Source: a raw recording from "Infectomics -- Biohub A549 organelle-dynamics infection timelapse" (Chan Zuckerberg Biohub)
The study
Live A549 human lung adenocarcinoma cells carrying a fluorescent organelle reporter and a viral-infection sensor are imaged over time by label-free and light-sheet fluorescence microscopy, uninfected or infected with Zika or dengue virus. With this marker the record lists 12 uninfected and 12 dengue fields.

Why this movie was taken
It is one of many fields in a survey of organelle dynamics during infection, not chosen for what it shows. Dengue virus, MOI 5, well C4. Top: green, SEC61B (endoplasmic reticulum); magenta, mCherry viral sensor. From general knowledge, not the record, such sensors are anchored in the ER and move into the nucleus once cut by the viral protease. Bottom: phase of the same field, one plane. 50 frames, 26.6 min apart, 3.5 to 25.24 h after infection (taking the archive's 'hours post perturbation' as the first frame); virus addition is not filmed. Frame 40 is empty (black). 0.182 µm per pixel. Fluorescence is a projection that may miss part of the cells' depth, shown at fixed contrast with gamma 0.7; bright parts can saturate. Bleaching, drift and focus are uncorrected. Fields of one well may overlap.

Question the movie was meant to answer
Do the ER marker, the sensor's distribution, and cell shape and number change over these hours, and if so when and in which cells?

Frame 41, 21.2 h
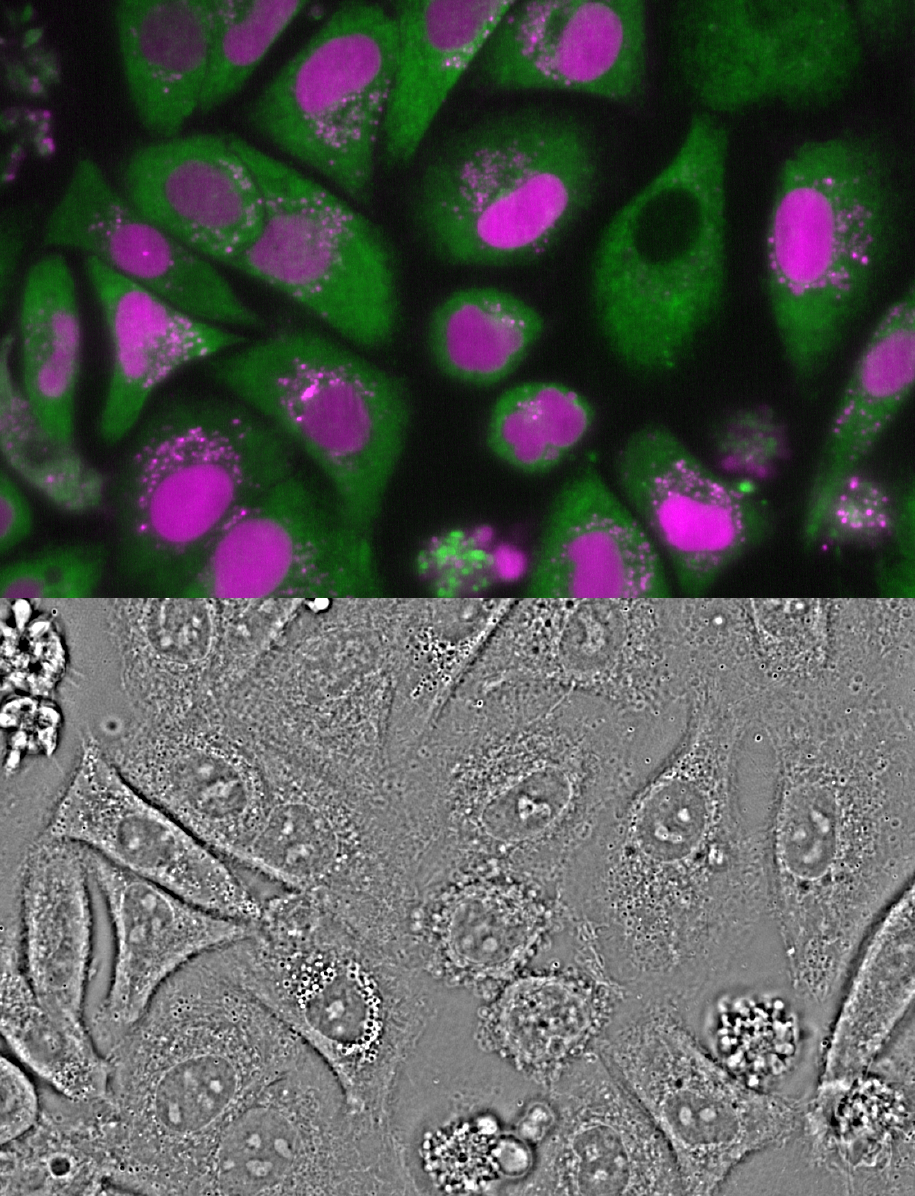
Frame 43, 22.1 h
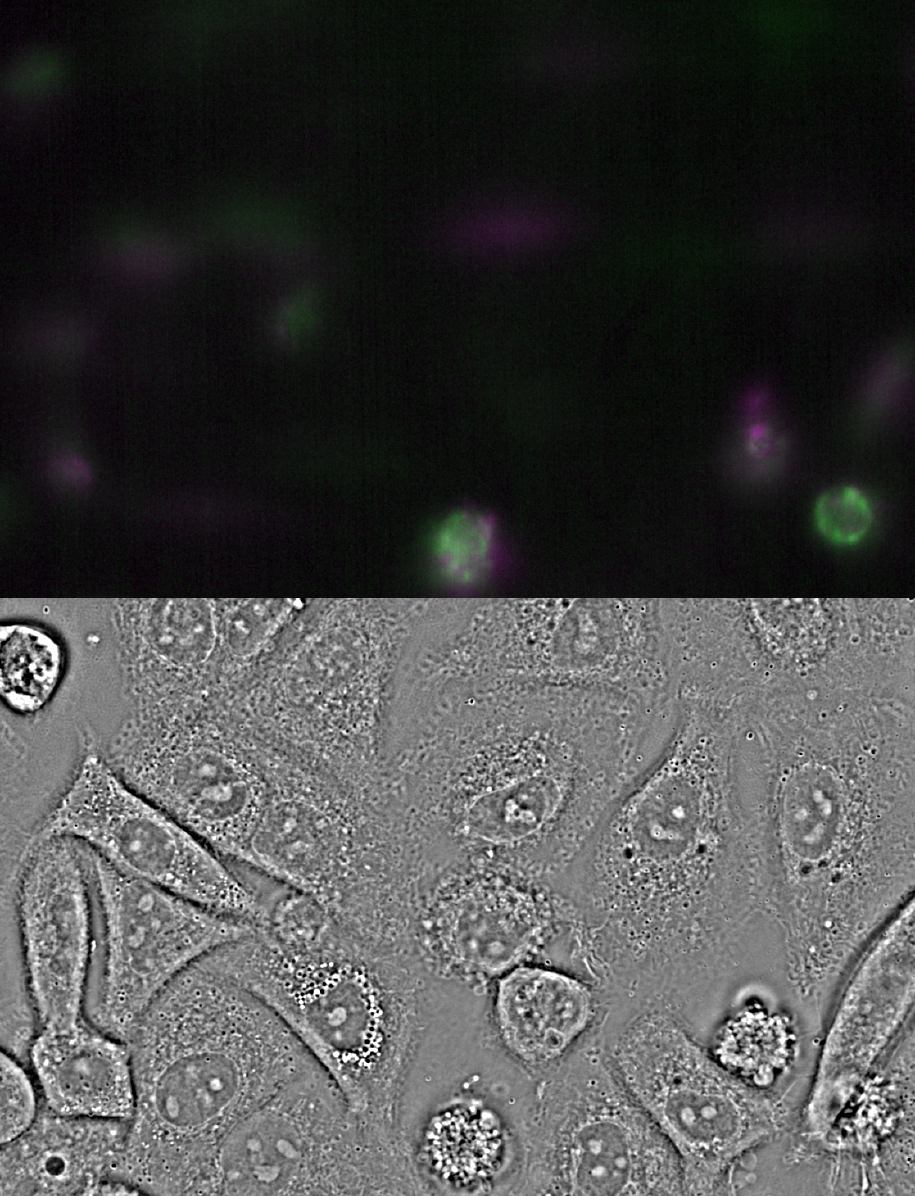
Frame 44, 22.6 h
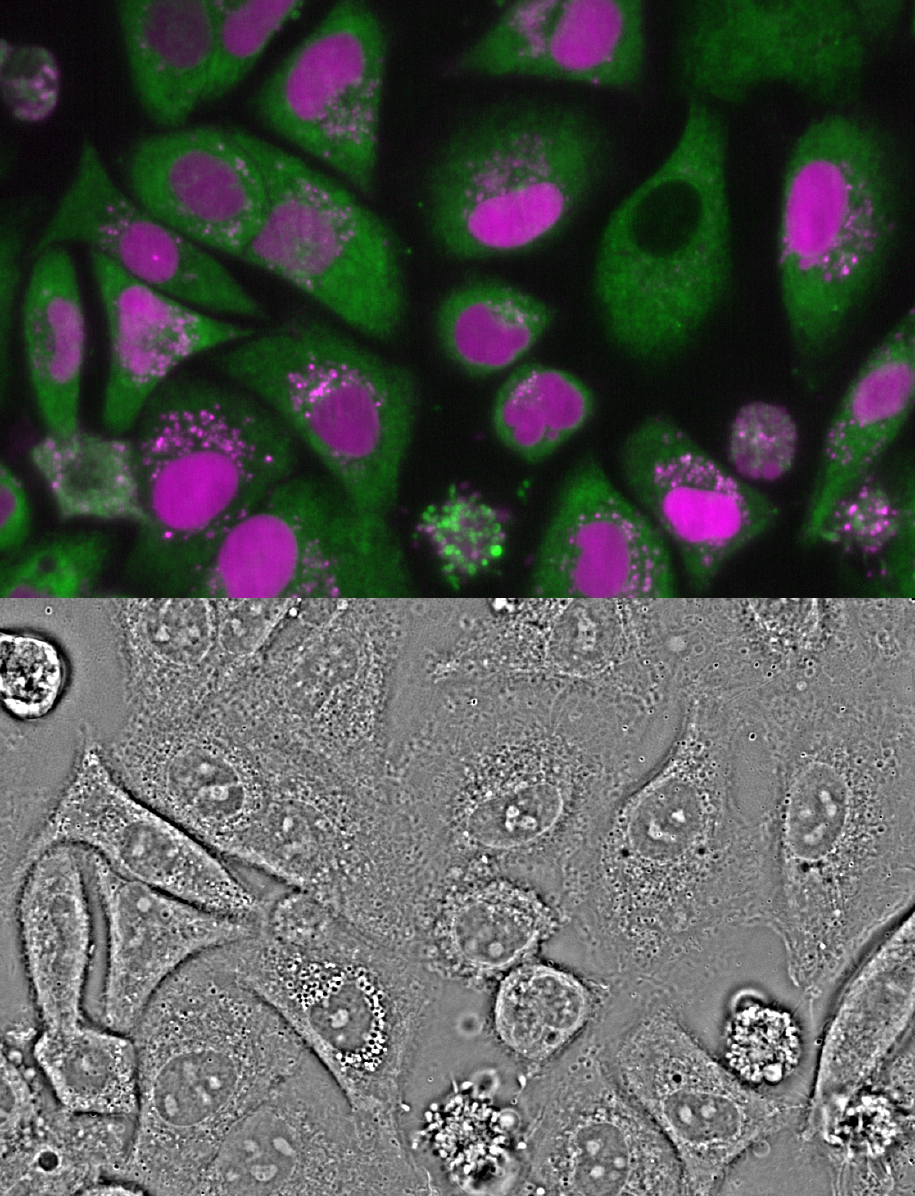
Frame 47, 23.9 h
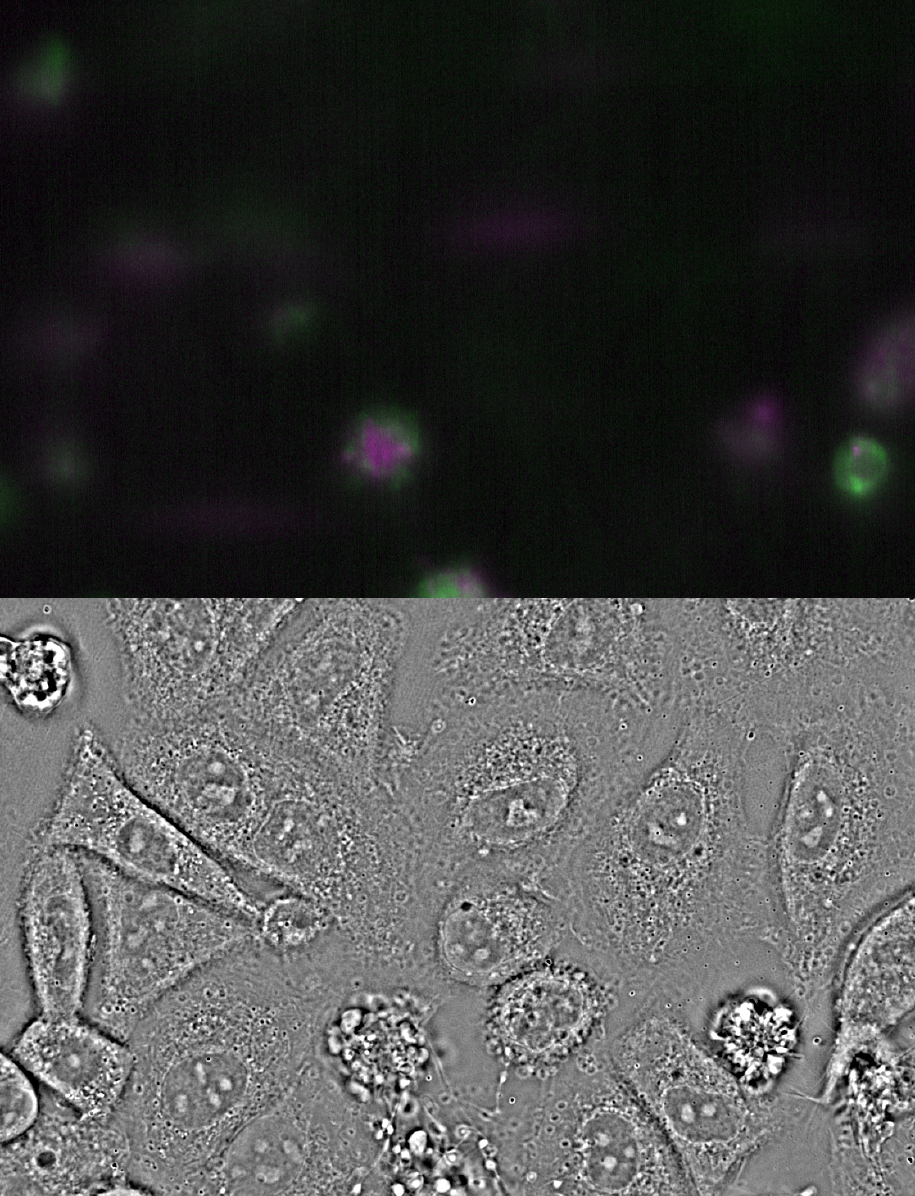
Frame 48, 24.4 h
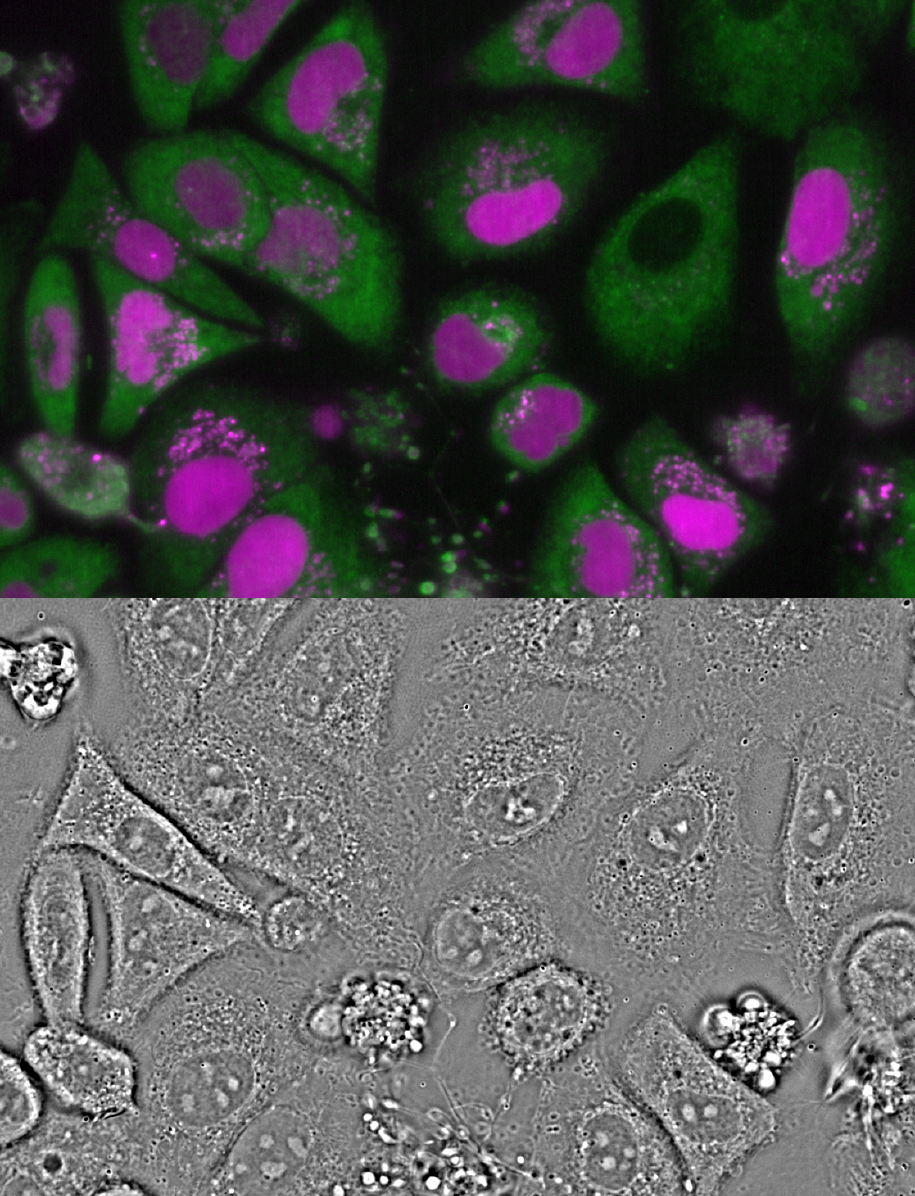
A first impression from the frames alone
Death is abrupt and not predicted by how early or how strongly the protease sensor became nuclear. Seen: flat cells with bounded mCherry-filled nuclei and spread SEC61B become blebbed bodies within one 27-min interval from about 20 h. The three cells that first gained nuclear mCherry diverge: the lower middle one dies, while two very bright ones are still flat at the end. The granular cell dies with only moderate nuclear mCherry. Established: the sensor should report viral protease cutting, and it saturates once its substrate is used up. Inference: death timing depends on a later switch-like step or on individual cell state, not on the time since first protease activity. The sample is small and the movie ends while deaths are still accumulating.

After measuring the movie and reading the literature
Dengue protease sensor is a weak death clock
In 60 dengue-infected lung cells followed in one well, 23 died, mostly suddenly, and across the three fields neither how early nor how brightly a virus-protease sensor lit up clearly told which would die, although in one field earlier-lighting cells did die more.

The reader's examples are real, but the general claim is only half supported. In the movie it came from, earlier sensor rise did go with death: cells that died reached a quarter of their plateau earlier (7 of 21 died; AUC 0.91; p=0.01 after correcting for 14 measures, 0.04 without one doubtful edge cell). Of three first-rising nuclei, one died and two lived, and the granular cell died with about half the signal of the brightest survivors. Deaths start at 16.4 h, earlier than stated.

Following 60 sensor-bearing cells in three fields of well C4, 23 of which died, the relation fades. Earlier half 13/28 dead, later half 10/30; brighter half 9/28, dimmer 14/30. No pooled measure survives correction (smallest p=0.28), and the main movie's relation is absent in field 001000 (0.51, 14/26 dead). Deaths follow half-rise by 6.9-16.5 h, as variable as death time itself. But pooled intervals run to 0.76, so only a strong common clock is excluded.

Abruptness is well supported: an automatic texture step appears in 20/23 dying cells and 2/35 survivors, both of which look altered late. Four deaths adjoin an empty frame, and some cells had been rounded for hours.

Uninfected fields showed no blebbed bodies in the frames viewed. Four of six cells with almost no mCherry died in C4 and two did not; whether they were infected is unknown.

Could the data handling produce this? Projection mixes cytoplasm into early nuclear readings and blurs onset; gamma was inverted, but two nuclei saturate, bleaching is uncorrected, and partial depth may dim rounded cells. These weaken any true correlation, so a null result could partly be manufactured by them. Fields are excerpts of one well, cells at edges are poorly measured, and 37 of 60 are censored. They cannot produce the abrupt phase change, which persists in sharp frames.

My reading, inferred: near-synchronous infection, a sensor above 80% of peak by 15.5 h in 52/58 cells, then a sudden apoptosis-like death after a variable delay. A later viral switch or host state is untested: no caspase, inhibitor or viral RNA readout exists. The nearest paper opened, PMC9640912, timed a similar reporter in 23 dengue-infected cells without death in the passages I read. What is new is small: an unsettled comparison of sensor timing with death. Independent wells and longer filming are needed.

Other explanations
1. Earlier protease onset relative to plateau really does raise death risk, diluted by small numbers and censoring: about 35%. For: main movie, corrected p=0.01, and pooled direction. Against: 0.51 in field 001000 (14 deaths), pooled corrected p=0.32.
2. Brightness mainly reports reporter expression: likely contributor, not exclusive. Early perinuclear mCherry varies from 0.04 to 0.36; normalising shrinks the level trend from 0.62 to 0.59 (all) and 0.52 (strict).
3. Slow or dim cells die more: about 10%. Slope 0.64, raw p=0.036, corrected 0.28; opposite in field 000000 (2 deaths).
4. Deaths from light or handling: about 5% as main cause. Uninfected fields show no rise in blebbed area; C4 fields rise from 2.4 to 5.9, 4.1 to 12.8 and 0.9 to 5.6% (the metric also picks up rounded cells). Virus alone is not proved: one well per condition.
5. Processing artefact: focus loss (fluorescence frames 43, 47, 49) and empty frames do not make the abruptness, since phase is sharp and bodies persist. See full report for what projection and display can distort.

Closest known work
Nearest: PMC9640912 (opened, passages; FlavER). Same: ER-anchored protease-released NLS reporter with an ER marker, live dengue infection, time to half-maximal nuclear signal in 23 cells, translocation from about 8 h. Differs: plasmid reporter, U2OS cells in the passages read, linked to ER intensity. I found no relation of reporter timing to death in the passages returned for death, apoptosis, dying and cytopathic. Left as new: a first small comparison of sensor timing with death, with an unsettled answer.
PMC8100109 (opened, passages): poliovirus-GFP in single HeLa cells, slope, maximum, midpoint and lysis time, relationships plotted in Fig. S1 (not viewed). Same question, other virus, virus-encoded reporter.
PMC10627821 (opened, passages): EMCV replication rate modestly predicts antiviral response, not death.
PMC7870884 (not opened; abstract): bistable apoptotic caspase switch model.
Ten searches found no dengue paper relating sensor onset to death time; the search covers only open titles and abstracts.

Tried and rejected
Automatic nuclear segmentation merged puncta with nuclei, so seeds were chosen by hand. Plain template tracking drifted; recentring was added and tests repeated on 49 better tracks (20 deaths; pooled half-rise 0.58, 25% rise 0.60, nucleus/perinucleus ratio level at 15.5 h 0.37 with p=0.075, brighter ratio dying more). A fixed red threshold for onset failed because projected cytoplasm exceeded it. Restricting to the 59 cells alive at frame 28 changed nothing. My first statement that no test survived correction was true only for the pooled data; the main movie's 25% rise does survive. Automatic phase step misses or delays deaths in cells that were already granular or rounded (24, 32, 13, 33, 56). Mitotic rounding (22, 36, first rounding of 1) separated from death; 21 censored at frame 46 as possibly mitotic. Seeds came from frame 23, so cells dead earlier or entering later are missed; lineage was not modelled. Main cell 5 and field 000000 cell 29 were counted alive but look unwell late.

